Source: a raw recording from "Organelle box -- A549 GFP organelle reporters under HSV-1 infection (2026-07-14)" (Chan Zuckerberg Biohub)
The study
Live human lung adenocarcinoma cells (A549), each well carrying one GFP-tagged organelle marker, are filmed uninfected or infected with mCherry-tagged herpes simplex virus 1 (HSV-1) at MOI 3, on a spinning-disk confocal.

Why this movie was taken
It is one of 16 uninfected control fields (wells A1, B1) for this marker, collected for comparison with 32 infected fields (wells C1, D1). It was not chosen for what it shows and may be uneventful. Four panels show the same field: top left, GFP-tagged NCLN (endoplasmic reticulum marker), a maximum projection that may not span the cells' whole depth; top right, label-free phase, one plane; bottom left, the virus's mCherry channel, one plane; bottom right, Hoechst (DNA), one plane. No virus was added to this well. Seven frames, at 0, 3, 6, 9, 12, 15 and 18 h after virus was added to the infected wells; 0.351 µm per pixel. Cells can move, divide or detach unseen between frames. Fluorescence is reduced in size, with gamma 0.7 and fixed contrast; the brightest parts can saturate. Bleaching, drift and focus are not corrected.

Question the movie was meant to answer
Without virus, do the NCLN-GFP signal, cell shape, cell number and nuclei change over 18 h, and how?

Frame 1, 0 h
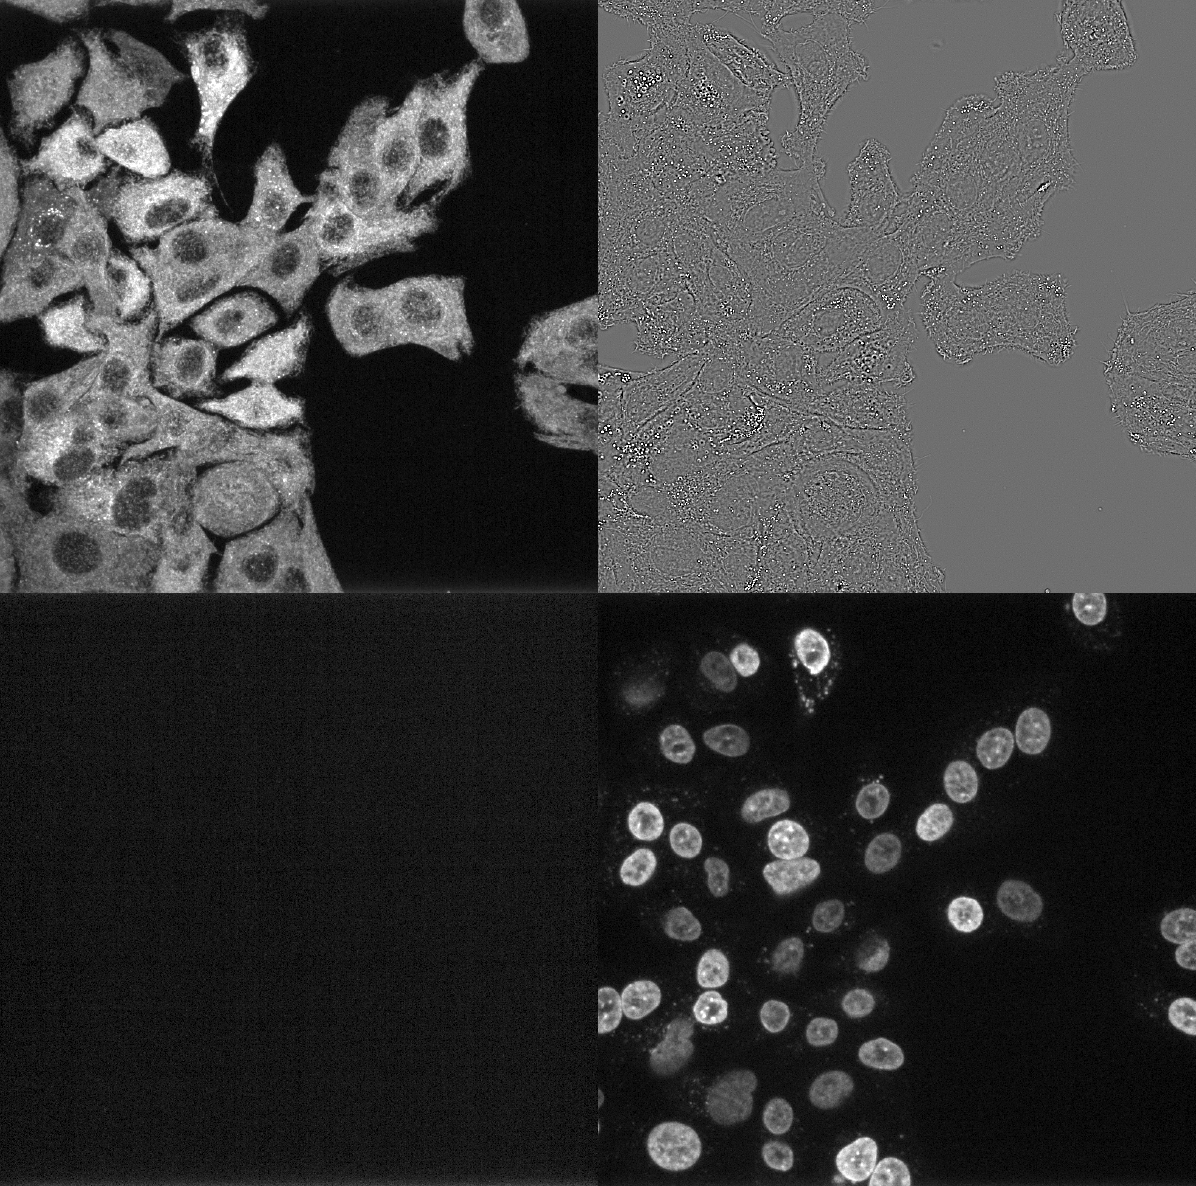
These A549 cells carry a GFP tag on NCLN (nicalin), an ER membrane protein. Other work places nicalin in a complex that partners the Sec61 translocon while multipass membrane proteins are being inserted (PMC9630114). The tag therefore marks the membrane network where these cells make, fold and export much of their protein, and which is continuous with the nuclear envelope. HSV-1 relies on this machinery for its glycoproteins, so this well shows how far ER, shape and nuclei drift without virus.

The cells look healthy and in interphase. NCLN fills the cytoplasm out to the cell margins and leaves the nuclei dark, as expected for ER, although single tubules are not resolved. Its level differs between neighbours, probably from uneven expression and from thickness, since compact cells look brighter than flat ones. A few cells have bright puncta beside the nucleus, perhaps ER whorls or tagged protein in lysosomes. One oval cell in the crowded region has no clear nuclear gap despite a Hoechst-stained nucleus, probably because ER above or below it fills the projection.

Most of about forty-five nuclei are smooth and oval, with no clear mitotic figure. The exceptions are two neighbouring cells at lower left, whose large nuclei are already lobed and sit beside bright NCLN patches, perhaps because these cells are polyploid. The mCherry channel is blank. The patch borders open substrate, giving cells room to spread and divide.

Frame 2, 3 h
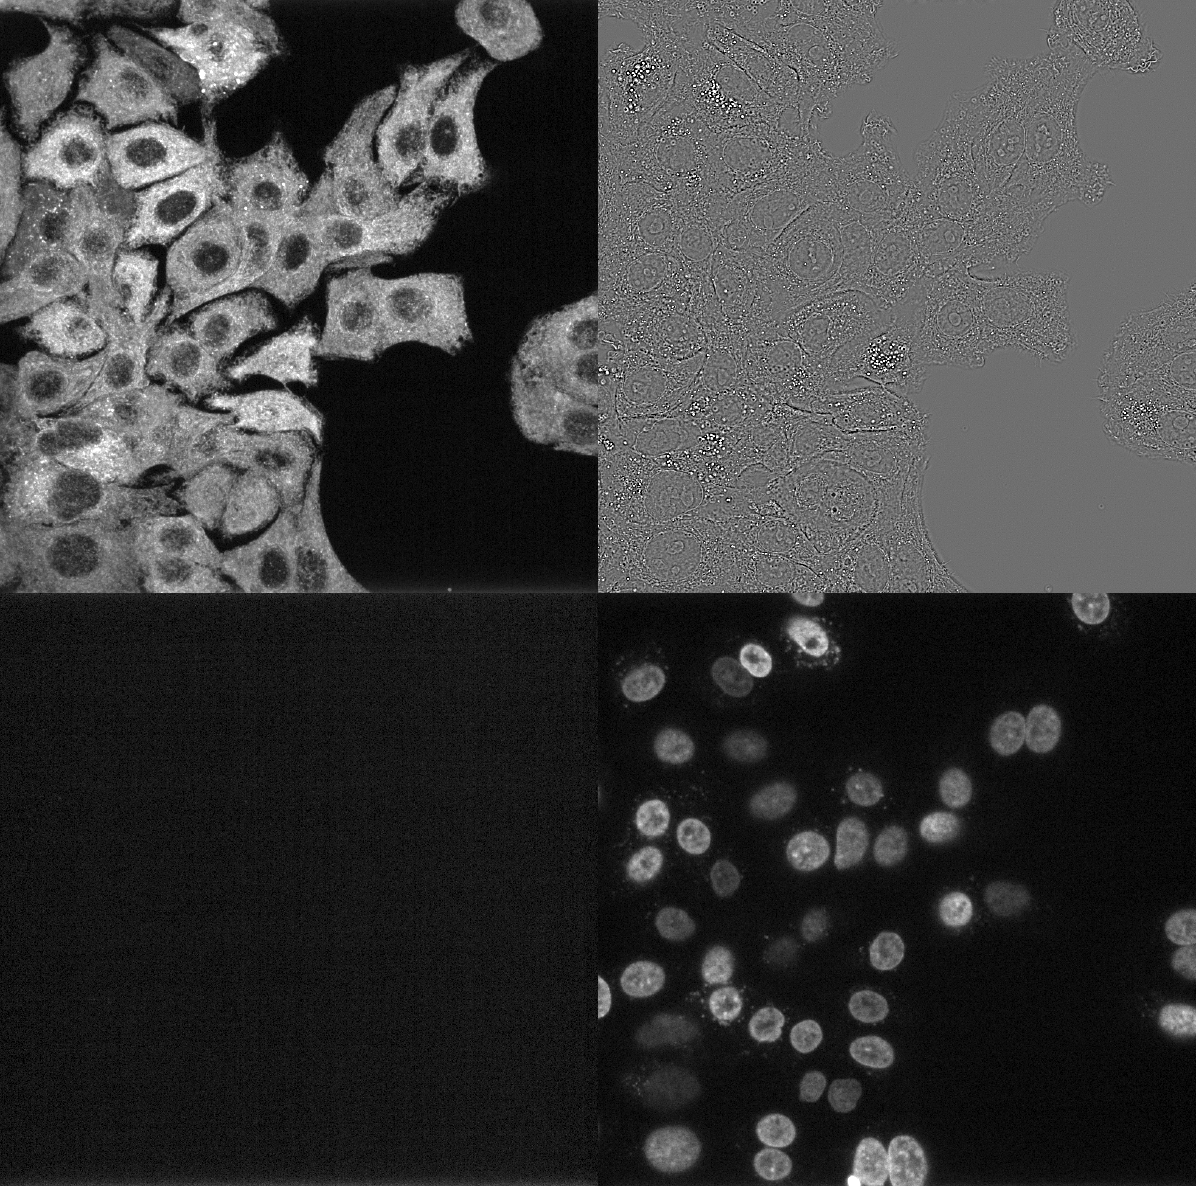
The cells keep growing and spreading, and one has probably divided. The oval cell whose nucleus was hidden by ER at 0 h has been replaced by two smaller cells pressed together, with two small nuclei where Hoechst showed one larger nucleus. Mitosis itself fell between frames. The earlier oval shape may have been rounding before division. NCLN fills both probable daughters at similar brightness, as expected if each inherits a share of the ER, and still covers their nuclei, probably because the cells remain thick.

Elsewhere, compact cells flatten and advance into open substrate, probably through actin-driven protrusion and new adhesions. Near the top, the spindle-shaped cell broadens and its thin tail shortens. The separate pair now meets the main patch, and the cells of the right-hand island close the gap between them. Nuclear gaps are clearer in several cells, as flattening would produce, although focus may contribute. NCLN shows no overall loss or collapse, and mCherry stays blank.

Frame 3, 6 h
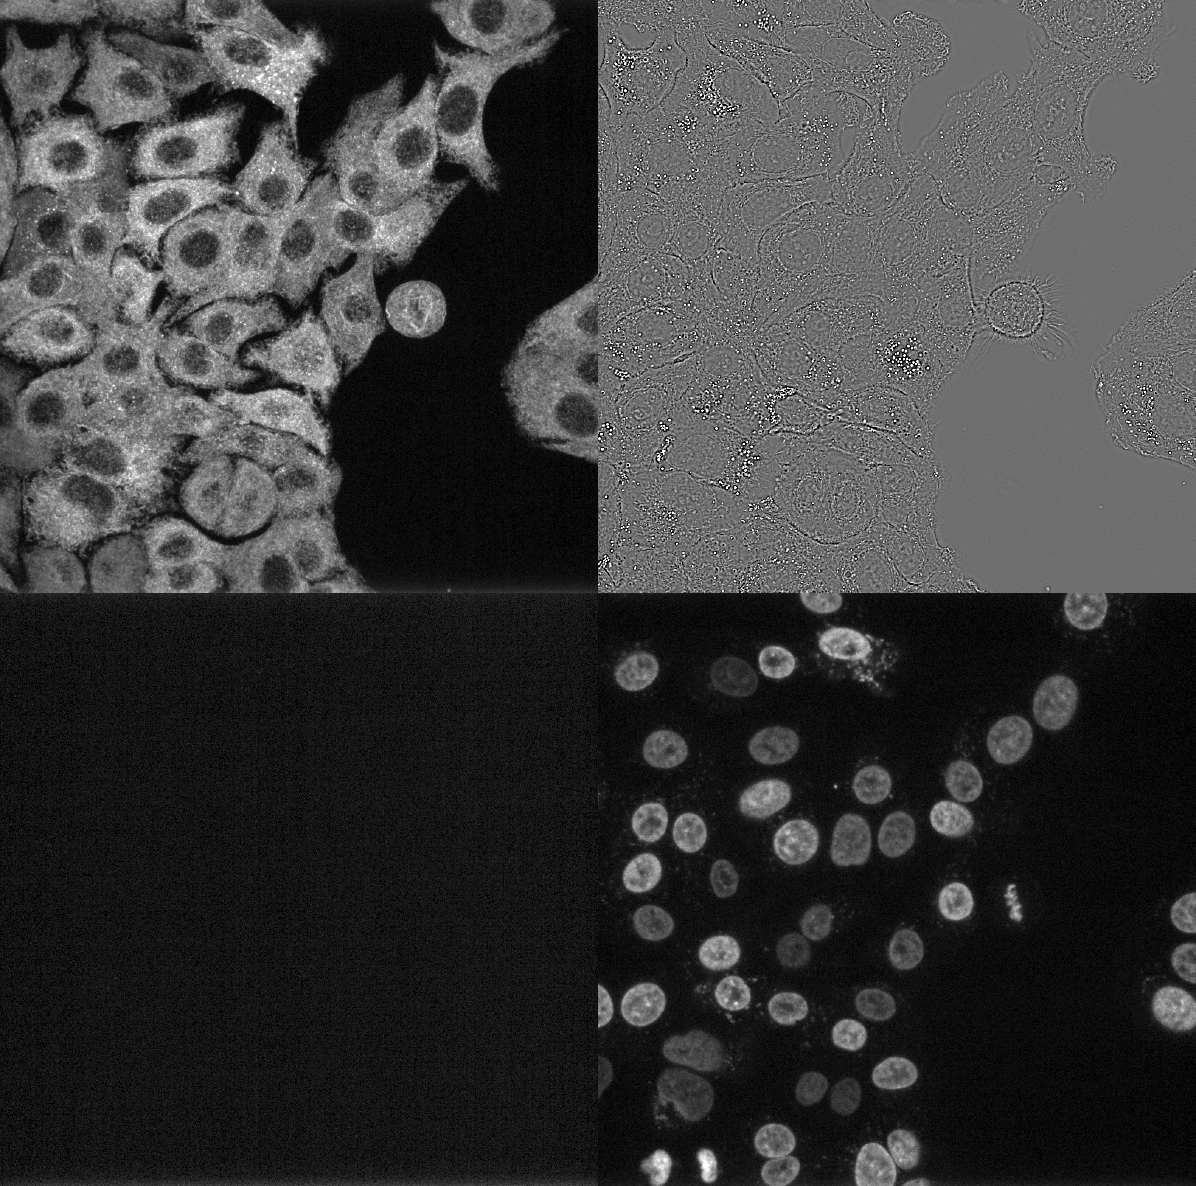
The cells are clearly cycling. At the free edge, the outer cell of a flat pair has rounded up for mitosis, and its chromosomes form a narrow plate seen edge-on, as in metaphase. Fine fibres radiate from it in phase, probably retraction fibres that keep it anchored. NCLN stays throughout this cell, with bright lines around a darker centre. That fits other work in which the nuclear envelope merges into the ER and membranes are pushed aside by spindle and chromosomes.

At the lower border, the cell with one large nucleus has become two rounded cells with compact, bright chromatin, probably in telophase. NCLN is similar in both, so the ER has been shared.

The probable daughters noted at 3 h remain rounded together, but faint nuclear gaps now show in NCLN. Near the top right, two neighbours separate and one stretches to the cell above, so edge cells remain motile. NCLN shows no general collapse, and mCherry remains blank.

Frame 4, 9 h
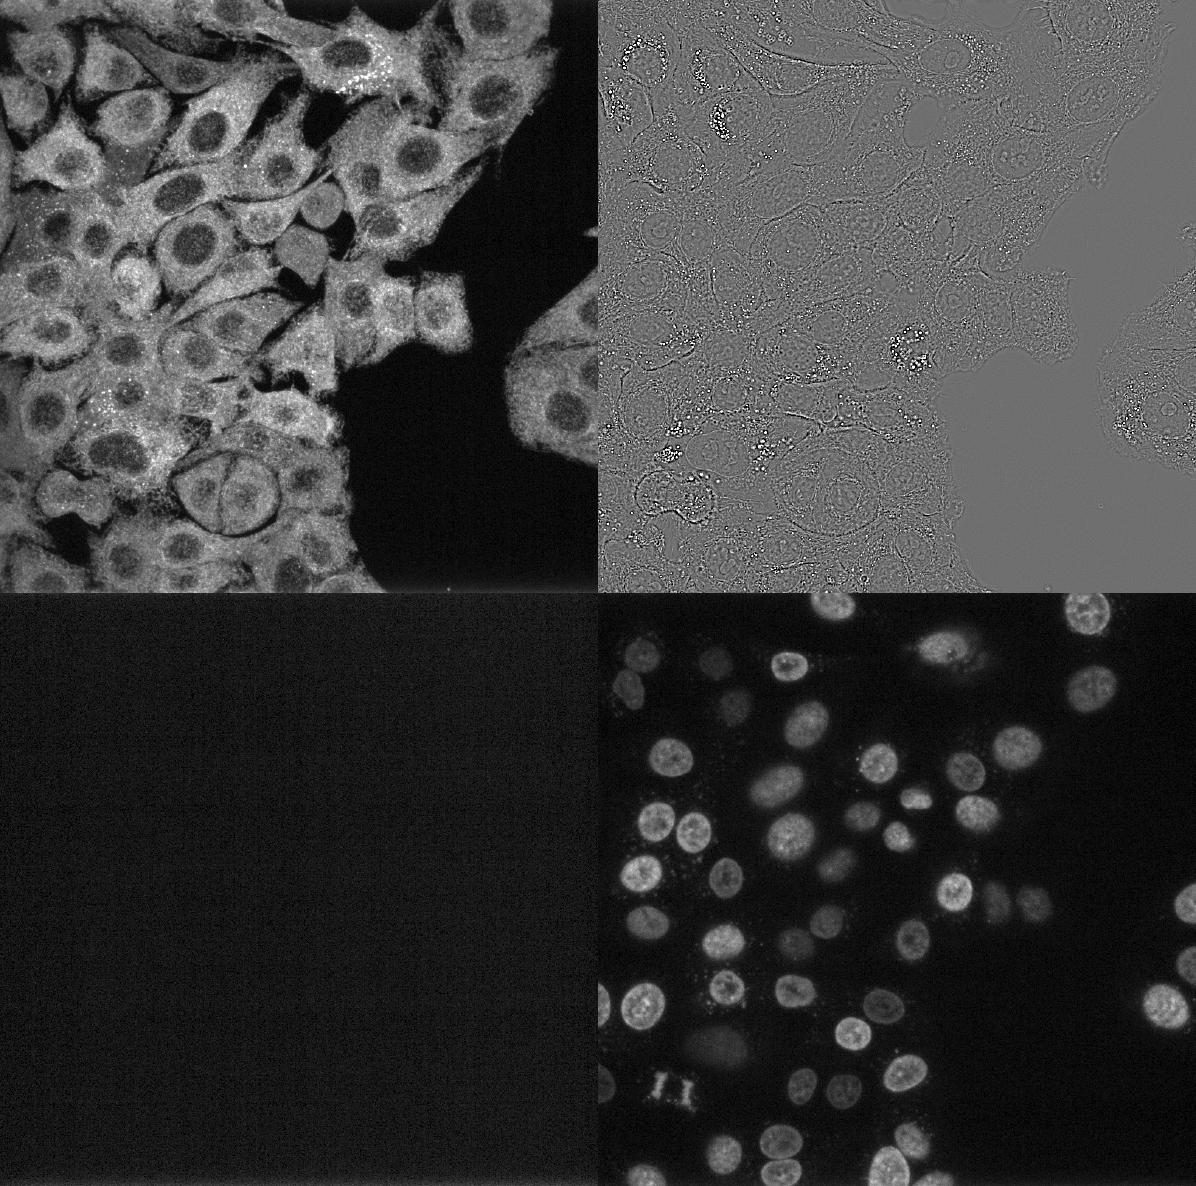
Division dominates this interval, and cells caught at different stages show how the ER follows it. The metaphase cell at the free edge has become two flattened daughters beside its old neighbour. NCLN fills both and faint nuclear gaps have returned, as expected once nuclear envelopes re-form and cells reattach. The telophase daughters at the lower border have also spread and moved apart.

Two neighbours in the patch centre have been replaced by four cells, so both probably divided. One pair is stretching out, while the other remains rounded with compact chromatin and no NCLN gaps, suggesting a more recent exit from mitosis. Two upper-left cells probably divided as well. At lower left, one large-nucleus cell is in anaphase, its chromosome sets parallel and its waist beginning to narrow.

The 3 h pair stays rounded but has a sharper boundary, perhaps confined by neighbours. A puncta-rich cell near the top has migrated about two nuclear lengths toward the upper-right cells. NCLN shows no general loss; mCherry remains blank.

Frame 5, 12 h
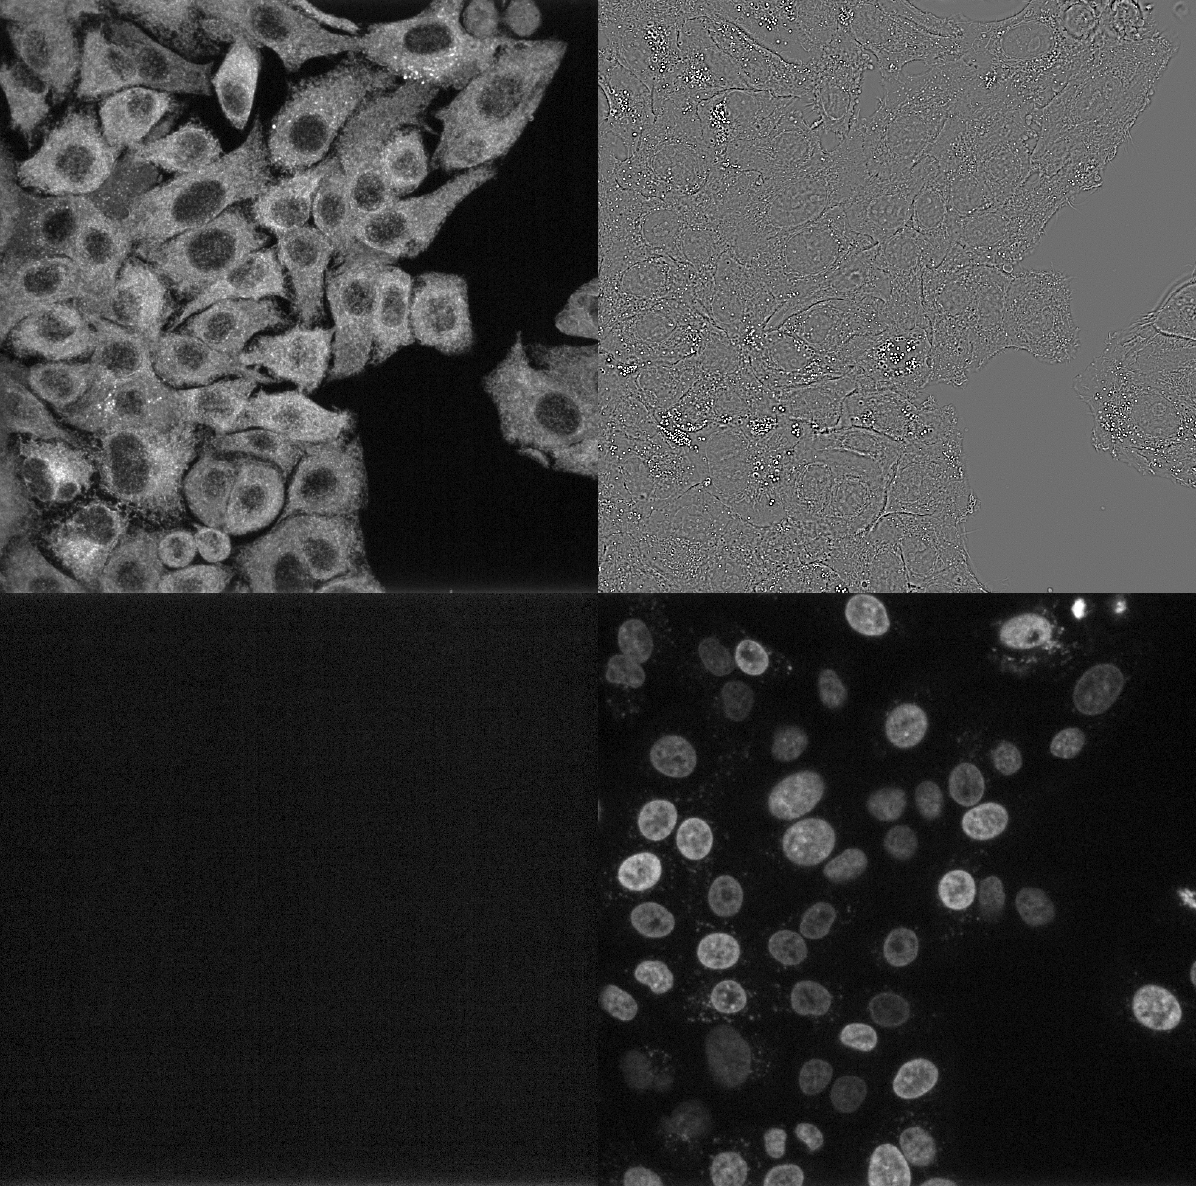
Division continues at several points, and one lineage re-forms irregular nuclei. The cell in anaphase at lower left has probably become the two nearby cells with lobed nuclei and bright NCLN beside them. Its own nucleus was already lobed, with bright NCLN beside it, from 0 to 6 h, so the daughters at least partly return to the mother's organisation. Lagging chromosomes or uneven nuclear-envelope reassembly could add to it, but none is seen. The NCLN patches probably reflect ER crowded into thick cytoplasm.

Elsewhere, the rounded central pair has spread and its nuclear gaps are back, so ER and envelope have recovered within 3 h. In the upper part of the patch, a spread cell with a nucleus of about 250 µm² has been replaced by two compact cells with nuclei of about 140 to 150 µm², so it probably divided. Two small round cells at the lower border, and a compact and a flatter cell near the upper-right edge, likewise replace one larger nucleus each. At top right, a rounded pair has compact, very bright chromatin, as in telophase, while a right-island cell has rounded with condensed chromosomes.

The 3 h pair still has not spread, and its boundary now curves around one cell, perhaps from overlap or early cell-in-cell engulfment. NCLN shows no general loss; mCherry stays blank.

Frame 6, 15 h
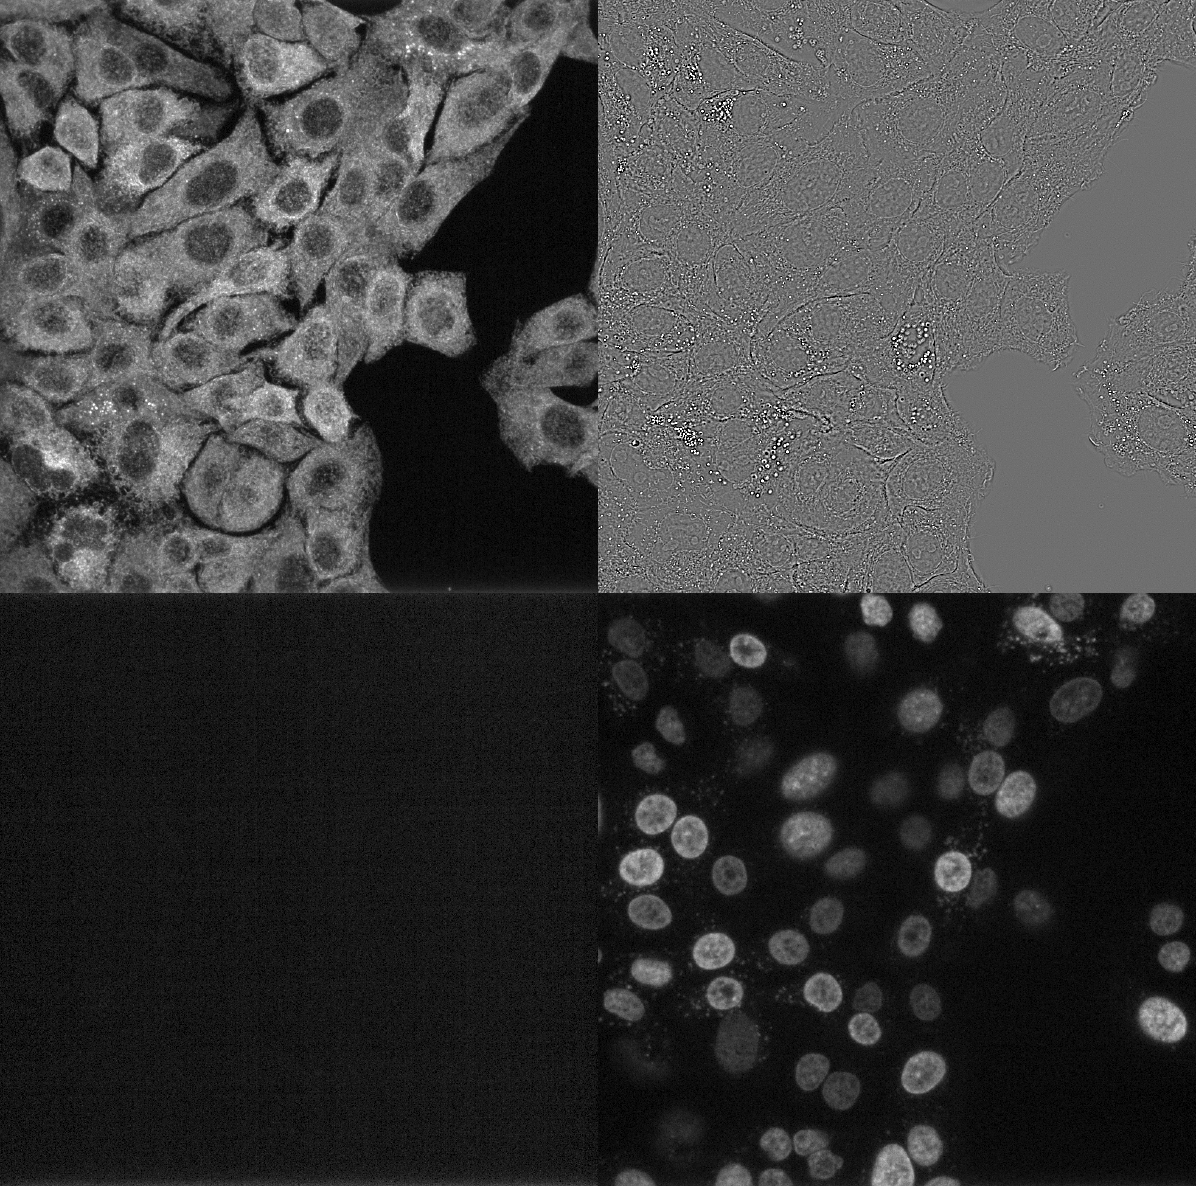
Cells caught mid-division at 12 h have finished cleanly, and others divided unseen between frames. The telophase pair at top right and the condensed-chromosome cell in the right-hand island have each given flattened cells with oval nuclei and NCLN gaps, so envelope and ER recovered within 3 h. At upper left, at the top border and at the lower free edge, two smaller nuclei replace one. The upper-left daughters remain compact, with ER probably covering their nuclei. At the lower border the small round pair has flattened, and an extra small nucleus beside it suggests another division there. More than sixty nuclei are now visible against about forty-five at the start, mostly through division, although migration contributes.

The 3 h pair still has two nuclei within one round outline. The curved boundary is fainter but can still be followed between the cells for part of its length, so neither engulfment nor fusion is well supported; stacking or tilt of the contact could explain it. The lower-left cells keep bright NCLN beside irregular nuclear gaps.

In the puncta-rich top cell, Hoechst still marks cytoplasmic dots, as it has since 0 h. They share the cytoplasm with the NCLN puncta but coincide with them only weakly, and other cells have such dots without NCLN puncta, so the two may be different vesicles. NCLN shows no general loss; mCherry stays blank.

